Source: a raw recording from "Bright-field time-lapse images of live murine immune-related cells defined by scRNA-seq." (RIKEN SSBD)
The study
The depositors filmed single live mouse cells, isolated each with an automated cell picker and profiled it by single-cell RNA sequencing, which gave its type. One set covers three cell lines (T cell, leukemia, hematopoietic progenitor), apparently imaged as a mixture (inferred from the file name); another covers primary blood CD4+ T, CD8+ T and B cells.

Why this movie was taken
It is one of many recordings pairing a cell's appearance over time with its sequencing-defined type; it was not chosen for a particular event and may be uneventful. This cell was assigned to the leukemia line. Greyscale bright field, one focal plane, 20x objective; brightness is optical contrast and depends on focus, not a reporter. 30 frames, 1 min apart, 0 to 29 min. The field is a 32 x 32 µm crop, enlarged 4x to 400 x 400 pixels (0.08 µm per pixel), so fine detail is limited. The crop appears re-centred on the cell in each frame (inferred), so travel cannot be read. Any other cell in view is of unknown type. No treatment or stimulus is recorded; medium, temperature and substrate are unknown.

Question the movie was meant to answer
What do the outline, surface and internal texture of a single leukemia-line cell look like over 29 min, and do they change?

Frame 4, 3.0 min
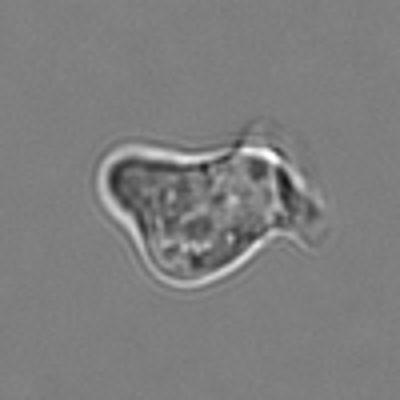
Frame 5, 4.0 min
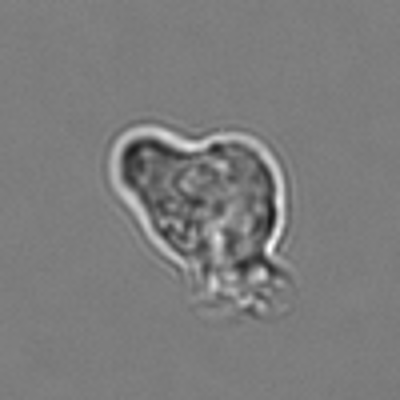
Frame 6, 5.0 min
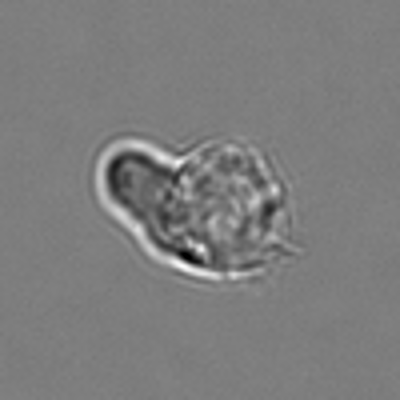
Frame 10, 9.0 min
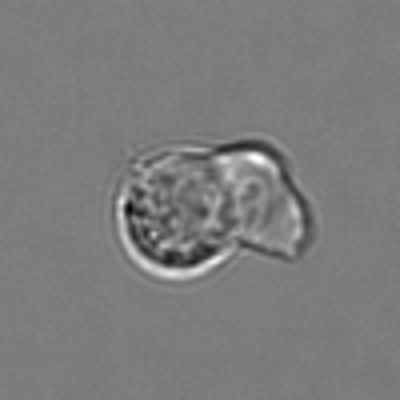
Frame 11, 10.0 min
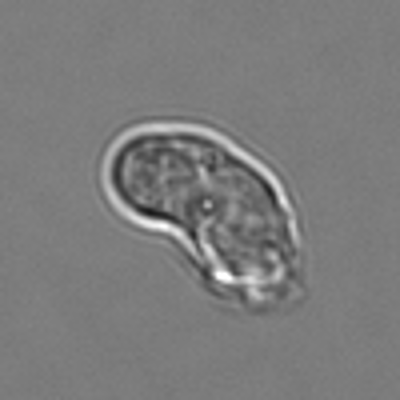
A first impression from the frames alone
Polarity direction is held for about 23 min, through near-rounding at 8 min. Laid side by side, the frames show the smooth end in roughly the same sector of the field from 2 to 25 min, wandering by up to about a quarter turn. Ruffles, flaps and veils keep appearing on the opposite side. The nearly round cell at 8 min raises its next flap (9 min) on the side where the veil stood at 7 min. My notes withdrew the stable axis and stressed new axes, which now looks too strong. Individual protrusions last a minute or two, so a longer-lived internal polarity memory, a persistent attachment or an external cue (flow, gradient, neighbour) may keep choosing the same side. This assumes the crop was never rotated.

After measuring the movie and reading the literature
Leukemia cell crawls straight, then turns
This one cell keeps its smooth end on one side for about 23 minutes most likely because that end is its rear: background texture in the crops shows it moving about 150 micrometres toward the ruffled side before it turns around.

The cell has a smooth, bright-rimmed end and an end that throws out flaps, spikes and veils, mostly lasting a frame or two. The first reader noticed that the smooth end stays in about the same sector from 2 to 25 min and asked whether memory, attachment or an external cue explains it. The observation holds: in those 24 frames the smooth end points to the upper left with a circular spread of 28 degrees. Its narrowness against a random walk is weak (p = 0.03-0.11), and over all 30 frames absent (p = 0.18; 0.053 with signed steps shuffled).

Travel was hidden because each crop is re-centred. The background carries a faint fixed texture; registering it links all 30 frames, with 83 of 83 closed triangles agreeing (70 of 70 at a threshold that no pair from different movies passes). Matches occur only unrotated, so quarter-turned crops did not produce the effect. The cell moved about 150 um to the lower right between 2 and 25 min, toward its veiled side. The smooth end is therefore its trailing end.

In the last four minutes the axis swings round, and travel swings with it: right, up, up-left, down-left, within 35 degrees of the front. Over the movie 26 of 29 steps lie within 60 degrees of the front. This survives replacing the crop centre by the body core, and removing the mean displacement, which tests uniform drift. Much of the strength comes from this single turn: within the straight run alone, raw coupling is not clear (p = 0.10).

Drift seems to exist in the collection, since a progenitor cell on another plate slid 388 um nearly straight in the same general direction. A T-line cell with the main cell's plate number did not move. Drift is an unlikely main cause, but a changing flow cannot be excluded from one crop.

Two of three other leukemia cells keep a knob in one sector for the whole movie. One moves away from it in 20 of 23 steps, though this does not survive removal of mean motion; the other couples weakly. The T-line cell lacks the pattern. The claim of crawling front-first is therefore made for the main cell only.

This matches known amoeboid polarity, a ruffling front and a longer-lived rear, nearest in human MEC-1 leukemic cells and also in HL60 and T cells. Fixed attachment is ruled out; a gradient remains open. Memory across rounding rests on one event. The record reports none of this. Uncropped fields, faster sampling around rounding and a myosin marker would test cause and mechanism, which are untested here.

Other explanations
1. Fluid or stage drift as main cause: about 6%. For: the plate-15 progenitor cell moves 388 um at 13.9 um/min, straightness 0.96, also to the lower right, and its pace varies too, so the main cell's slow spell does not exclude drift. Main vs plate13_12 steps correlate at 0.23 (p = 0.046). Against: coupling survives mean-drift removal; travel turns with the cell's axis; the plate-13 T-line cell has net 1 um and steps uncorrelated with the main cell (-0.04). Whether plate numbers denote imaging dishes is unknown, and a changing flow that also orients the cell is not excluded.
2. External gradient biasing direction: about 15%, compatible with the main explanation. For: straight run; plate13_12 has a similar mean front axis (326 deg). Against: that cell wanders (straightness 0.23), plate11_14 goes lower left, this cell turns around. Cannot be tested without uncropped fields.
3. Fixed attachment point: under 3%; the cell travels about 150 um.
4. Memory surviving a true loss of polarity at 8 min: about 7%. Heading is -30 deg before the pause, -59 just after (-41 to frame 25), but this is one event and one near-round frame.
5. Crop rotation: quarter turns excluded.

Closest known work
Nearest opened: PMC9763939 (passages read): human B-leukemic lines under confinement; MEC-1 cells highly polarized with pronounced uropods and actively migrating. Same: leukemia-line cells with uropod and amoeboid travel. Differs: human, confined. What is left as new is only another cell line, mouse and apparently unstimulated, in one movie.
PMC8595366 (passages read): HL60 neutrophil-like cells; stable front-rear polarity, strong rear resists reorientation through RhoA/myosin II; cites earlier directional-memory work. Differs: optogenetic, microchannels.
PMC2808253 (passages read): CCRF-CEM T cells, lamellipodium and uropod; microtubules needed for persistence. Differs: chemokine, ICAM-1.
PMC2276041 (passages read): T cells in collagen, ruffling front, uropod rear, straight runs alternating with local scanning. Differs: 3D, T cells.
PMC7010256 (abstract only): 10-38% of CLL cells polarize spontaneously in culture.

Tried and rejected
Automatic rim-brightness moment for the smooth end: disagreed with visible cases in many frames, so visual scoring has no automatic confirmation. First registrations left late frames unlinked or misplaced; better masking and filtering linked all frames. In plate11_14 two components remain at the strict threshold, so its total travel is less certain. In the progenitor movie only 51 of 110 pairs were accepted. The Rayleigh test treats frames as independent and was not relied on. Knob angles in plate11_14 and plate13_12 were read by eye, not blind. Angular narrowness in the other cells and raw coupling in the straight run were not clearly above chance.

